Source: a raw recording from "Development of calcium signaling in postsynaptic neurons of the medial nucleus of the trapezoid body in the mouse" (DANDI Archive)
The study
The authors image calcium in MNTB neurons, auditory brainstem cells each driven by a giant glutamatergic synapse (the calyx of Held), in slices from mice aged one day to three weeks, spanning hearing onset at about day 12. They give transmitter receptor agonists or trains of electrical stimuli and ask how calcium signalling changes with age.

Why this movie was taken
It is one recording of many, not chosen for what it shows, and may be uneventful. The slice is from a male mouse at postnatal day 14, stimulated electrically at 100 Hz; the session also lists 10 and 50 Hz movies. Stimulus times are not stored. Left: widefield GCaMP fluorescence (brighter when calcium rises), not corrected for bleaching. Right: dF/F against each pixel's running 40 s median after removing a linear trend, from -3.8% (black) to +11.4% (white); dark grey is no change. Paired light and dark edges there suggest tissue movement; horizontal bands or uniform shifts may be optical. Motion is uncorrected. 90 frames, about 2 s apart (every second raw frame), 0 to 178.4 s; pixels binned 4x4. Brief events may be missed. Scale and orientation are not recorded, and no structures are labelled.

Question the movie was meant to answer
Does calcium in MNTB cells change during 100 Hz stimulation at this age, and if so where, when and for how long?

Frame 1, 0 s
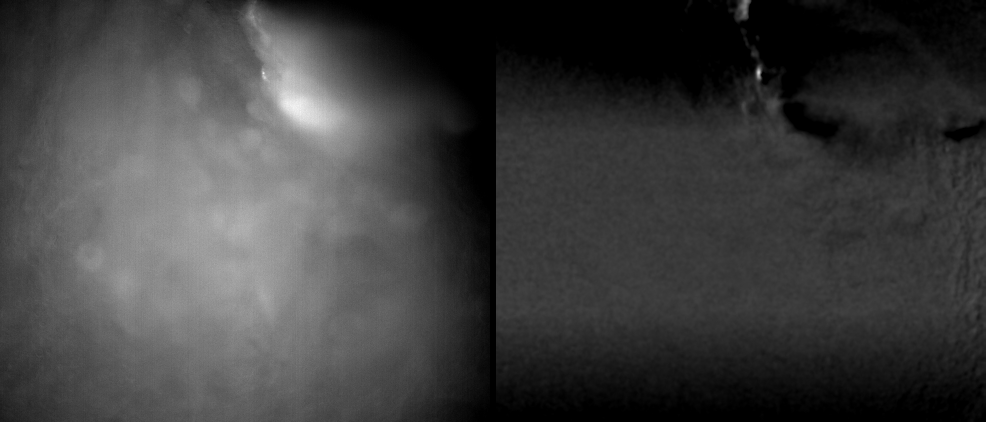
The MNTB neurons in this slice appear to be at rest, with no cell yet showing a calcium rise. Each principal neuron is a rounded cell whose soma is gripped by one calyx of Held, an excitatory terminal with hundreds of release sites. From other work, a spike in the calyx releases glutamate, AMPA receptors depolarise the soma, and the neuron fires almost one for one, passing sound timing on as glycinergic inhibition. Calcium is thought to enter mainly through AMPA and NMDA receptors and secondarily through voltage-gated L, P/Q, N and R channels (PMC3289649); buffers, pumps and exchangers then remove it. By P14, just after hearing onset, brief AMPA currents, strong potassium conductances, NMDA currents that persist but have become briefer (work cited in PMC3289649) and probably rising buffering should keep calcium entry per spike small. A 100 Hz train tests whether spikes that close together still outpace clearance and let calcium build up in the soma.

GCaMP shows several soft, rounded profiles, probably somata, only slightly brighter than the surrounding neuropil, consistent with low resting calcium, though scatter from deeper tissue blurs them. None stands out in dF/F. The intense, sharp-edged region is probably the stimulating electrode or a tissue edge, and its paired light and dark borders fit movement; the darker horizontal bands look optical, so neither indicates cellular calcium.

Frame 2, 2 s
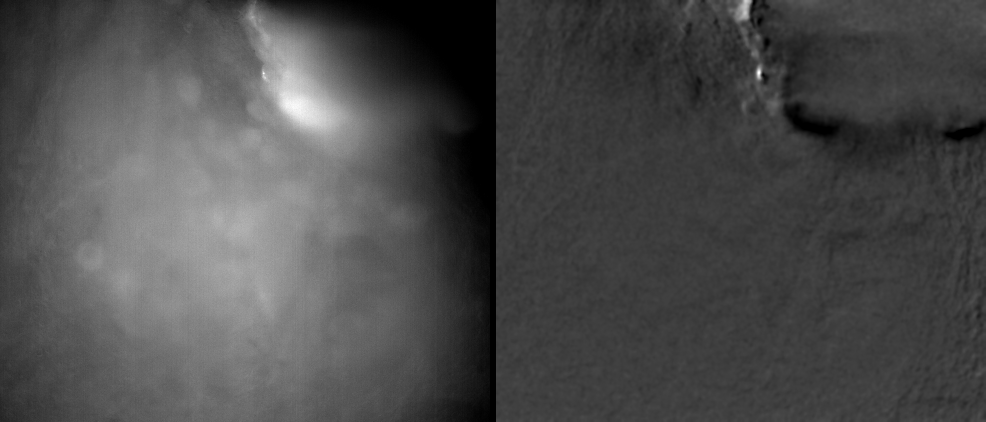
The MNTB neurons still appear to be at rest: no soma-shaped calcium rise emerges from the neuropil in GCaMP or dF/F. Any calcium entry from spontaneous calyx-driven spikes is therefore either absent or too small and brief to register here. At P14, fast clearance and buffering could keep isolated spikes below detection, so a quiet signal does not prove that the cells are silent.

The dark horizontal bands vanish together across cells and cell-free areas within one sample, which supports the earlier optical reading (a brief change in illumination or camera readout) and rules against a synchronous calcium recovery. The light and dark edges beside the bright structure persist and follow its outline, as expected if the tissue or electrode sits slightly off its later position. Away from that border this gives a usable quiet baseline for judging the train, which should appear as rounded, cell-sized brightening if calcium accumulates in the somata.

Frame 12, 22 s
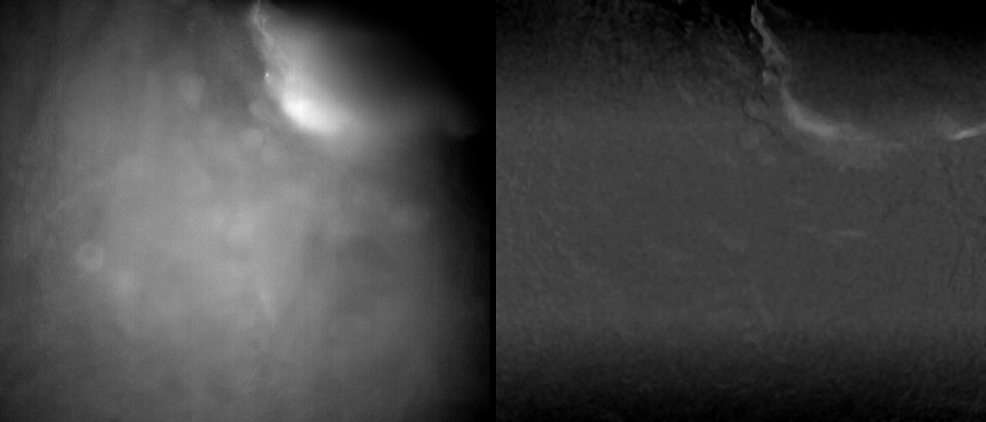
The MNTB neurons still show no convincing response to a train. A driven response should start abruptly in many somata within one or two frames and then decay as pumps and exchangers clear calcium, but no such onset appears. Two rounded, soma-sized profiles beside the bright structure, and a short streak deeper in the tissue that may be a neurite, are faintly brighter by 22 s. They emerge gradually, along with the reversal of the structure's border from dark to light, so slow drift or refocusing is the likelier cause; a weak, slow calcium rise in those cells cannot be excluded.

The bright structure itself shifts in GCaMP by roughly a tenth of a soma width, supporting the earlier movement reading, so small signals near its border need caution. The new dark bands cross cells and cell-free areas alike, so they do not show calcium falling.

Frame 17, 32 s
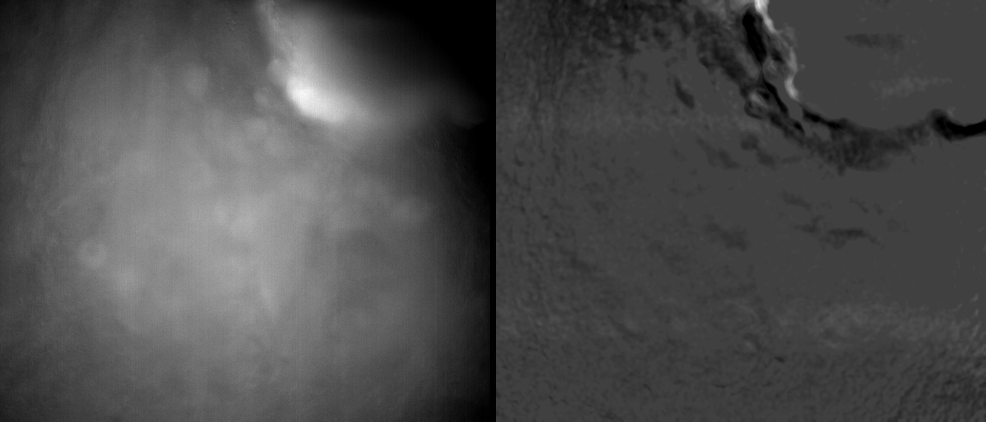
The MNTB neurons are carried along as the slice shifts between 28 and 32 s, in two roughly equal steps, still without a detectable calcium response. The displacement is graded: the bright structure moves by about half a soma width, whereas a ring-shaped soma far from it moves by about a sixth of one, and the somata keep much the same brightness. This gradient suggests that tissue was pulled along with the structure, perhaps through electrode contact or slice relaxation; whether the train caused this cannot be told.

The two somata and the streak that were faintly bright hold steady until 28 s, then turn dark or edge-paired as the structure's border reverses. Calcium clearance should not switch along tissue edges this way, so displacement now explains those signals better than a slow calcium rise. A dip of just under 1% at 24 to 26 s affects somata and neuropil alike and is largely gone by 30 s, so it is probably optical.

A train driving strong entry should brighten whole somata, and none does so here. The flat dF/F areas are weak evidence of quiet, because the running median can absorb a step or sustained change near this moment.

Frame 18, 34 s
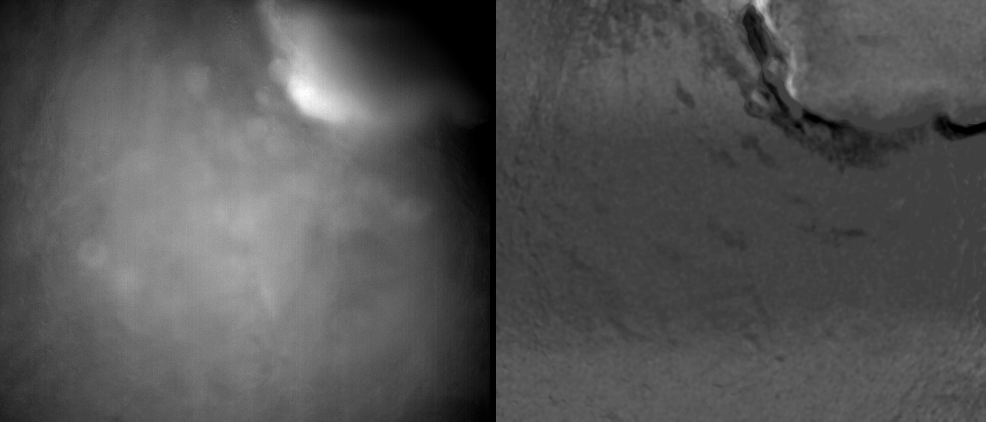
The MNTB neurons still show no calcium rise that can be tied to a train. A driven response should follow the cells, with each soma brightening more than the neuropil around it. Here dF/F instead rises by a percent or two in broad horizontal zones above and below a nearly unchanged middle zone. The rise includes the bright structure and the dark area beyond it, where no neurons are visible. Synaptic calcium entry would not respect such boundaries, so a change in illumination or camera readout is the likelier cause. A small neuropil signal hidden beneath it cannot be ruled out.

In GCaMP, the ring-shaped soma and the rounded cells beside the bright structure keep nearly the same positions and contrast with the surrounding tissue. The dark patches and edges left by the earlier shift also persist in the same places, so the slice has not sprung back. The structure's border still creeps slightly in the direction of the shift, so only the tissue away from it has settled.

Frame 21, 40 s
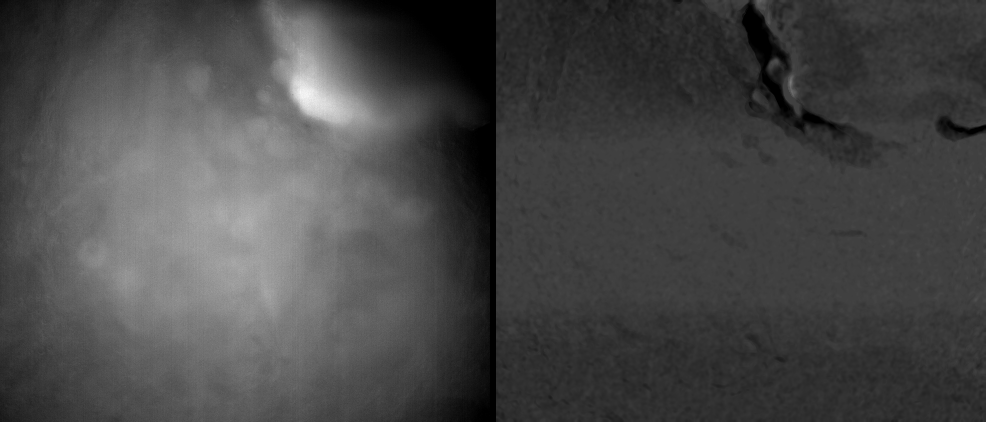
The MNTB neurons still show no calcium response. The somata keep their positions and their contrast with the neuropil in GCaMP, including the ring-shaped cell and those beside the bright structure, and none brightens as a whole in dF/F.

The broad zones above and below the middle stay bright through 38 s, then turn darker than baseline together by 40 s, including over the bright structure, while the middle barely changes. Calcium clearance should fade from active cells without reversing sign along straight boundaries, so this strengthens the optical reading and leaves no sign of a train ending.

The dark soma-sized patches left by the shift grow fainter although the cells do not visibly move. This is probably the running median adopting their new position, rather than calcium recovering. Small, brief calcium entry cleared between samples remains possible, so the quiet somata do not show whether a train has been delivered.

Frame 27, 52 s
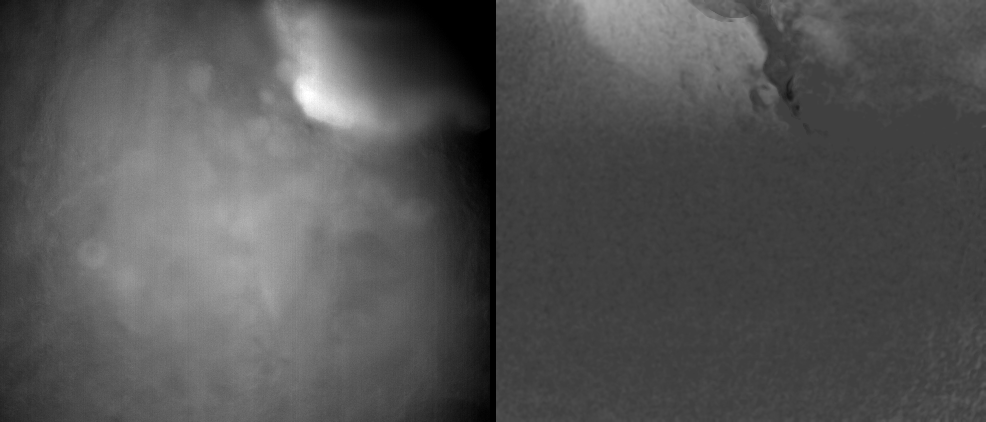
The MNTB neurons still show no response as individual cells, and the brightening beside the bright structure at 52 s is mostly not a local event. In GCaMP, tissue in the pale patch brightens by about 4% between 50 and 52 s, but tissue farther along the same horizontal level brightens by 3 to 4%, and the lower zone does so too. The upper and lower zones had been dimmed together and now recover within one sample, while the middle somata stay flat. Synaptic calcium entry would not act on separated zones at once, so the optical banding has probably lifted.

The rounded soma inside the patch, and those next to the structure, do not brighten above their surroundings, as directly driven principal neurons should. The patch's curved edge was faintly present at 48 s and does not advance, so it is not a spreading calcium wave. Its outline is probably produced by the trend removal and running median used for dF/F, because GCaMP shows no local rise of that shape. A neuropil signal of a percent or less could still be hidden beneath the change in shading.

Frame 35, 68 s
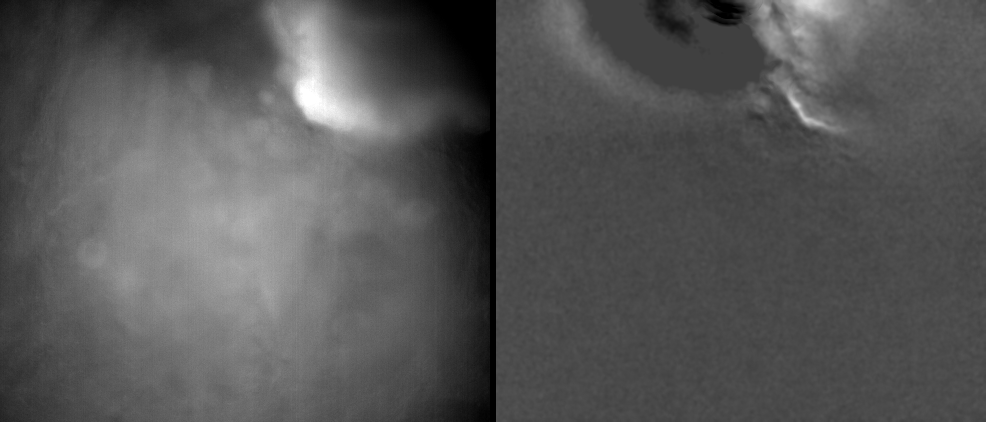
The MNTB neurons still show no calcium rise of their own, and those beside the bright structure are now being shaded or displaced. A dark patch appears in GCaMP at the edge of the imaged field by 66 s and spreads inward by 68 s, dimming neuropil by at least a tenth and veiling a rounded soma. Calcium clearance could not readily do this: it would lower each active cell toward rest, not darken unstimulated-looking tissue along one advancing front. Something out of focus crossing the light path, or local tissue movement, is likelier. The structure's newly bright rim and the paired edges on nearby somata show that movement accompanies it.

The pale patch seen in dF/F until the shadow arrives has no matching rise in GCaMP, where that tissue stays almost level from 52 to 64 s, so it was not a neuropil response. As the shadow enters, the rest of the slice brightens by about 0.7% within one sample and begins to fade by 68 s. This is the nearest thing yet to a response in time course, but it is almost uniform, and neither the ring-shaped soma nor its neighbours rise above the neuropil. Light redirected by the intruding object is likelier; diffuse calcium entry spread by scatter remains possible.

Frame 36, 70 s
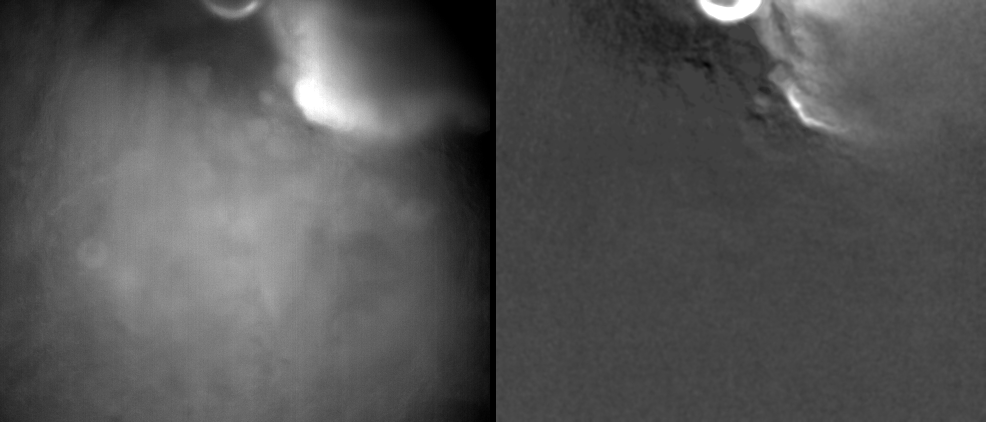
The MNTB neurons still show no calcium response. What changes is probably outside the cells: a sharply rimmed, rounded object, wider than a soma, enters at the edge of the imaged field beside the bright structure by 70 s. Its thin bright rim around a darker centre fits a gas bubble refracting light better than a neuron filling with calcium, which should brighten across its cytoplasm. This supports the earlier shading explanation. If the bright structure is the electrode, the gas could come from electrolysis during stimulation, but oxygenated bath solution can also release bubbles, so it does not date a train.

The structure's border has been pushed by about a tenth of a soma width since 64 s, which accounts for the bright rim and the marks on nearby somata. The pale halo left in dF/F at 68 s gives way to smooth grey patches and dark veins; with shading underway, that loss cannot be read as calcium clearance. The faint field-wide lightening has fallen to less than half its peak without outlining any cell, and the ring-shaped soma and its neighbours, well away from the object, do not change relative to the neuropil.

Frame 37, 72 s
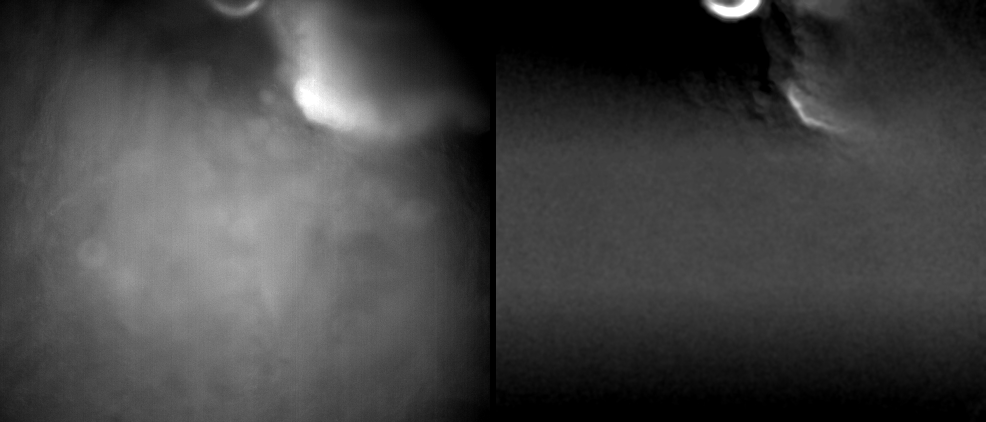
The MNTB neurons still show no calcium response. Those in the middle of the slice, including the ring-shaped soma, keep their brightness and contrast with the neuropil between 70 and 72 s. This is where a train-driven rise could be read most reliably, and no soma brightens as a whole.

The tissue above and below them dims together within one sample, by about 4% at the extremes, and the bright structure loses much of its raised dF/F too. Pumps and exchangers could not lower calcium along straight boundaries shared by cells and cell-free areas, so this is probably the optical banding again. It adds to the shading at the edge of the field, so the deeper darkness there does not mean that the shadow has spread or that cells have cleared calcium.

The probable bubble stays at the field edge and shifts only slightly. The structure's bright rim persists but is weaker, and the border has begun to ease back toward where it lay before the bubble came.

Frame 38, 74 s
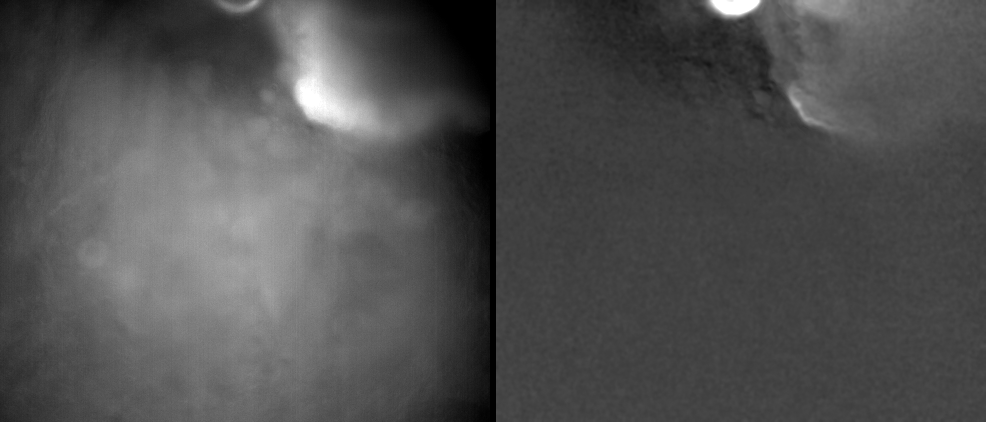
The MNTB neurons are still at their calcium baseline. With the banding gone at 74 s, dF/F is nearly uniform across the middle and lower slice, and the ring-shaped soma and its neighbours stand out no more than before. If a train had left calcium lingering for seconds in these somata, this flat background should have shown it as rounded bright cells. Small entry cleared within a sample could still be missed.

The dimming at 72 s reverses within one sample in cells and cell-free areas alike, which supports its optical origin. What remains is a milder dark patch at the edge of the field, next to the probable bubble, so local shading persists beneath the banding. A soma-sized profile there looks paler than its surroundings, but it does not rise clearly above baseline, so uneven shading or displacement explains it better than calcium entry. The structure's bright edge also persists, and the border has returned only about half-way to its position before the bubble.

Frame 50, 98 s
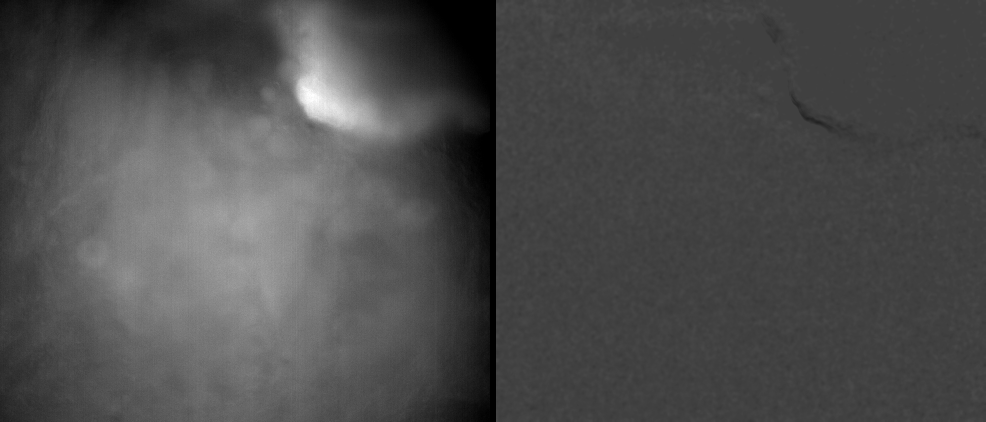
The MNTB neurons stay at their calcium baseline through these 24 s, with no soma brightening as a whole in dF/F, including the ring-shaped cell. GCaMP often releases calcium slowly, over a second or so, though the version used here is not stated, so a strong response to a sustained train should have outlasted the gap between samples. Either no train came here, the calyces failed to drive these cells, or each spike admitted too little calcium to detect.

The probable bubble retreats from the edge of the field, leaving only a trace by 82 s and nothing by 84 s. As it goes, the bright structure's border slides back to its position before the bubble by about 78 to 82 s and then slightly past it, so the contact zone recoils once the bubble is gone. The border therefore turns from light to dark and weakens again by 98 s, with a faint paired mark on a nearby soma; neither is calcium clearance. The dF/F darkness beside the bubble's place fades gradually to about 90 s, but GCaMP shows that tissue still dim, so the running median has adopted the new level and the tissue has not recovered.

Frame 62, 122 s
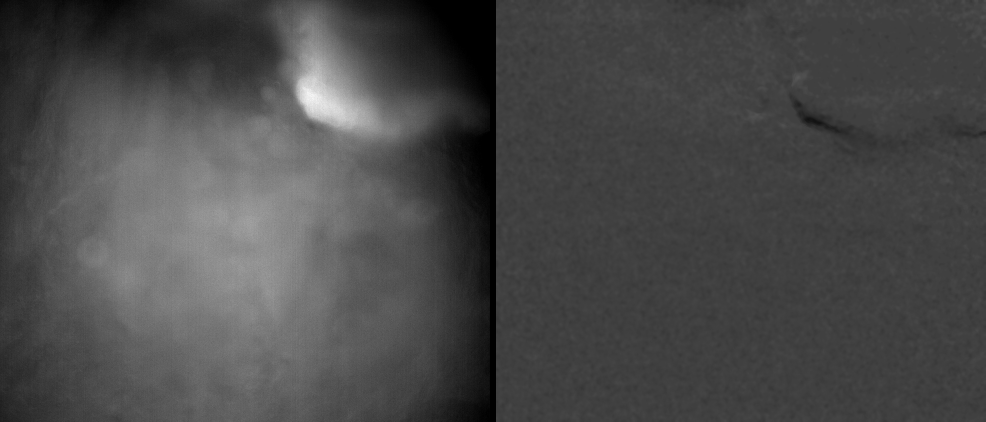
The MNTB neurons remain at their calcium baseline through 122 s: no soma, including the ring-shaped cell, brightens as a whole in dF/F. The ring-shaped cell's GCaMP contrast with the neuropil drifts down very slightly, as slow bleaching or defocus would produce. This adds another stretch without the lingering, cell-shaped rise expected from a strongly driving train, though weak or quickly cleared entry would still escape detection.

What changes is the position of the bright structure and the tissue touching it, by less than a tenth of a soma width. Its edge turns from dark to light by 102 s, is lightest at 114 s as the border reaches its furthest point, then reverses to dark by 122 s as it slides back. A small mark beside the nearby somata does the opposite, dark from 106 to 114 s and pale by 122 s. Opposite signs that reverse together fit back-and-forth displacement, not calcium entering and leaving cells. This contact zone is still moving, for reasons the frames do not show.

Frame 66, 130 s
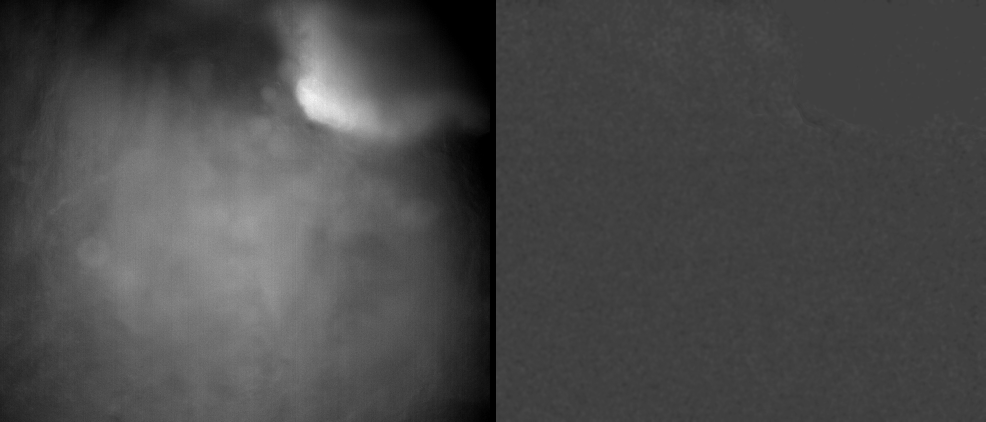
The MNTB neurons remain at their calcium baseline through 130 s. In the mid-slice neuropil and somata, including the ring-shaped cell, GCaMP contrast is unchanged and dF/F is flat, so this stretch again lacks the lingering, soma-shaped signal that a strongly driving train should leave. Small entry cleared quickly by buffers and pumps could still be missed.

The dark edge of the bright structure fades steadily from 122 s and is barely visible by 130 s, together with the small pale mark on the nearby somata. Their joint fading fits the contact zone moving less relative to its recent position, rather than cells recovering calcium. It does not prove that the zone is still: dF/F over the structure becomes almost noise-free, which probably means its brightness is drifting steadily and the running median is following it. A very faint, diffuse lightening beside it outlines no soma, so it is not convincing calcium entry.

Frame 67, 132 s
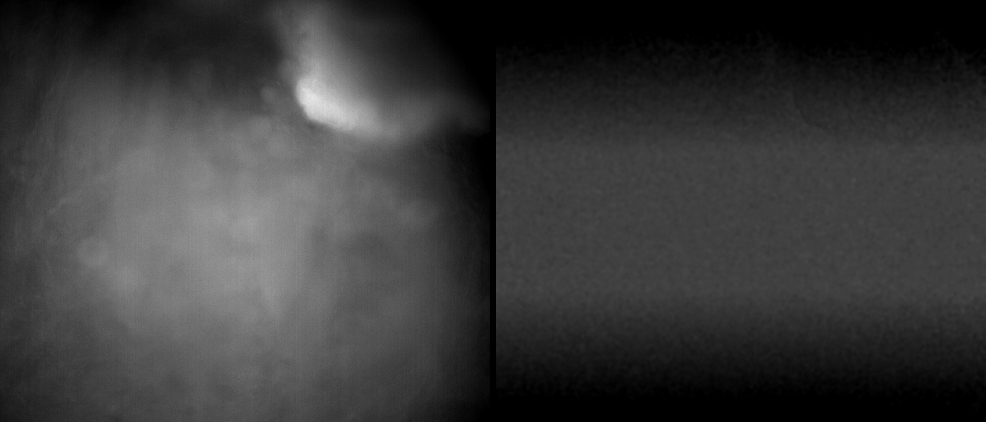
The MNTB neurons in the middle of the slice stay at their calcium baseline between 130 and 132 s. The ring-shaped soma keeps its contrast with the neuropil in GCaMP, and no cell stands out in dF/F there, where a train-driven rise would still be readable.

Above and below this zone, somata, neuropil, the bright structure and cell-free areas all lose signal together within one sample, by nearly 4% or more toward the extremes. Calcium extrusion proceeds separately in each cell and could not produce a loss graded along straight, slice-wide boundaries, so this is probably the banding seen at 72 s, perhaps a mismatch between illumination and camera timing. It neither marks a train nor shows that one has ended.

For this sample, cells in the shaded zones are poor witnesses: a rise of a percent or two could be masked there. The outline of the bright structure is barely visible, so no new displacement is evident.

